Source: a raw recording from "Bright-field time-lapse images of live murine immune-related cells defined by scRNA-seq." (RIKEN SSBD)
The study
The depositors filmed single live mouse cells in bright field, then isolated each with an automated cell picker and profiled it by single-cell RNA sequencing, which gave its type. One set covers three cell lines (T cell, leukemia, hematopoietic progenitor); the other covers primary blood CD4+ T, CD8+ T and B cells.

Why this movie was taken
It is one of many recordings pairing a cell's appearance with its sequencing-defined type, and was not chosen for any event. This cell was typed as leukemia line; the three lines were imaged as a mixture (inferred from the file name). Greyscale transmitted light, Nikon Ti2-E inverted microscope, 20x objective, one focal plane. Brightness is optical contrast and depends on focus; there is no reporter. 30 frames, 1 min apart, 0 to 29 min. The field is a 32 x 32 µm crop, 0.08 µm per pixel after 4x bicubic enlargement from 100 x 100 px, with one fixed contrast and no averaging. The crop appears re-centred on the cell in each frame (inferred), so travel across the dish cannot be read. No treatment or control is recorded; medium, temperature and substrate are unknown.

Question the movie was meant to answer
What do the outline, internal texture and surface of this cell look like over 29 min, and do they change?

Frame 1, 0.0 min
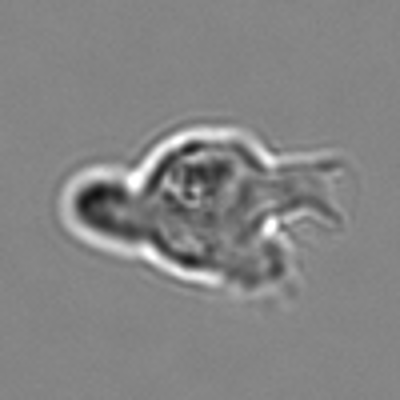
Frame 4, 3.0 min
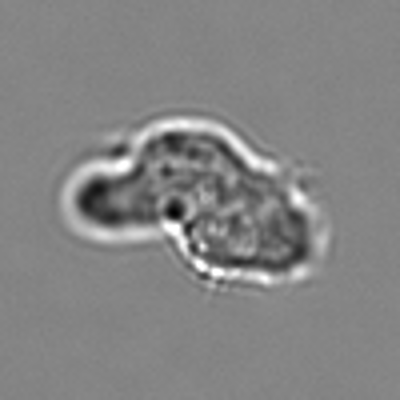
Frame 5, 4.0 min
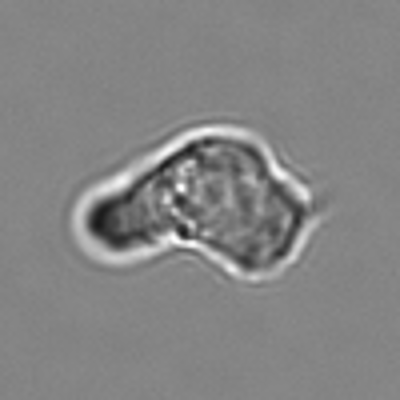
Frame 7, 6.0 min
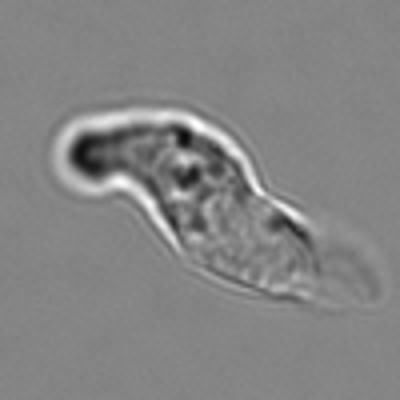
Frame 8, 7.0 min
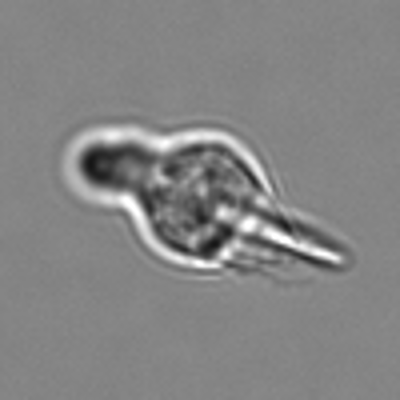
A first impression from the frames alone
One pole stays fixed on the dish for 29 min while the rest of the cell is rebuilt every minute. Seen: the lobe is present in all 30 frames. By the background-texture registration in my notes it stays within about 1-2 µm of one spot, while the body extends to about 27 µm, collapses to about 16 µm and swings around it. Known: in crawling leukocytes the uropod is normally dragged along or released as the front advances. Inference: front activity continues fully while rear release fails, so protrusion and rear retraction are uncoupled here. Causes could be a sticky or weakly contractile rear, or capture by the dish or debris. The fronts may also simply grip too weakly to pull the rear free.

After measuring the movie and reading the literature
One leukemia cell held by one end
In one of three leukemia cells that could be judged, a blunt knob at one end stayed within about 2 µm of the same spot for half an hour while the rest of the cell kept changing shape and swung round it by about 75 degrees; what held the knob is unknown.

Leukocytes crawl by pushing a front and releasing a rear, the uropod. The first reader proposed that in this leukemia cell the rear stays fixed while the rest is rebuilt. What cannot be tested comes first: there is no adhesion image, traction, myosin or uropod marker, so cause and identity stay open.

The fixity is real in this one cell. The crop follows the cell, so excerpting alone hides it; I recovered the field frame from background texture. All 29 steps register clearly, with closure error 0.25 px. The lobe stays within 1.9 µm of its mean place for 29 min, while the centroid shifts 11 µm, the far tip 31 µm and the body axis about 75°. Removing the background around the lobe changes offsets by at most 0.16 µm, so the lobe's own halo does not create the result. Single-plane imaging cannot say whether the lobe touches the dish. Enlargement and fixed contrast cannot produce fixity, and no frames were averaged. Debris in a same-plate sister movie stays still to about 0.1 µm; this movie lacks its own landmark.

'Rebuilt every minute' overstates it: whole-outline overlap drops below 0.6 in 3 of 29 steps.

The fixed lobe repeats in 0 of 5 other movies. In 2 of 2 other lobed cells, one leukemia and one progenitor, the lobe travels. One more leukemia cell also stays put, without a fixed lobe, and keeps almost as much area always occupied (55.7 against 61.8 µm²). Staying put is therefore not peculiar to this cell; the fixed knob is, in 1 of 3 scorable leukemia cells.

Is the lobe the cell's own rear? I think so, at about 65% together with adhesion: a stalk joins it to the body and sister cells carry similar lobes. But the test that it turns with the body came out weak: a slow shared trend, circular-shift p 0.067, no minute-scale link, and a reversed relation in the last ten frames. Nor is the lobe visibly tugged when the cell lengthens. Stuck debris held by the cell therefore keeps about 18%. Weak front grip, weak rear contraction and chance sticking cannot be separated.

The record reports none of this, and no paper was found. The behaviour is known in kind: neutrophils lacking filamin-A or with inhibited myosin keep an anchored tail while the front advances; infected or drug-treated and Pecam1-null neutrophils are related. What remains new is one clean example in a leukemia line, of modest interest.

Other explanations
1. Lobe is, or is stuck to, separate debris or a cell fragment on the dish: about 18%. For: constant smooth look, body overlapping it in frames 14-18, failed turning test, no tugging. Against: continuous stalk and similar lobes carried by 2 sister cells.
2. Fronts grip too weakly to free an ordinary rear: about 30%, overlapping the best explanation (the rear still adheres). For: some fronts look out of focus or raised (inference). Untestable here.
3. Weak rear contractility (myosin, ROCK or filamin type): about 12%, also overlapping. Against a strong form: length falls 22.8 to 16.6 µm in one minute (frames 11-12) and 26.6 to 22.6 µm (frames 7-8), though with the lobe fixed this is front or body retraction, so it says little about the lobe itself.
4. Body hanging and swinging passively from the lobe: about 6%. Against: new fronts and length changes.
5. Registration artefact: about 3%. Halo bias excluded. A camera-fixed pattern with a shifting dish is opposed by debris in same-plate plate8_62, still to SD 0.04 and 0.08 µm in 7 measured frames over 13 min, but this movie has no landmark of its own. Cross-movie pattern matching was uninformative.

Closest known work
Nearest: PMC3808352 (opened). Mouse neutrophils lacking filamin-A polarise and extend pseudopods but fail to retract the uropod, with low RhoA and phospho-myosin; its Discussion says myosin-light-chain-kinase-inhibited neutrophils keep a tail 'tightly anchored to the substratum' that lengthens as a new front extends. Same: fixed rear, active front. Differs: engineered or drugged neutrophils in chemoattractant, thin elongating tail. Left as new: only an example in 1 leukemia-line cell with no recorded treatment, whose body swings about 75° round a blunt fixed lobe.
PMC9630475 (opened): infected, blebbistatin- or Y-27632-treated human neutrophils, uropod retraction defect with polarised front.
PMC10431918 (opened): Pecam1-null neutrophils cannot detach the uropod from matrix; rear hold by adhesion.
PMC4848558 (opened): describes RhoA/RhoB-null macrophages with motile bodies and impaired tail retraction.
PMC7010256 (opened): leukemia (CLL) cells polarise with a uropod; no anchoring in the passages read.
PMC3428288 (opened): T-cell uropods cycle through attachment, release and retraction.
PMC2808253: abstract only.

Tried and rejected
Stalk direction as proof that the lobe belongs to the cell: trend only; fails a circular-shift null (p 0.067), no minute-scale correlation, reversed in the last 10 frames. Always-occupied area as a measure of a fixed lobe: also high in plate8_62. Lobe tugging with body length: none. Cross-movie background match: no match, uninformative because fields need not overlap. Halo-moment axis, outward direction and halo circle fit: failed, discarded. Length list of a check: coordinate error, discarded. Whole-movie travel of plate14_86 (62 µm) and its zero always-occupied area rest partly on unreliable links; only its two well-linked stretches are quoted as travel.

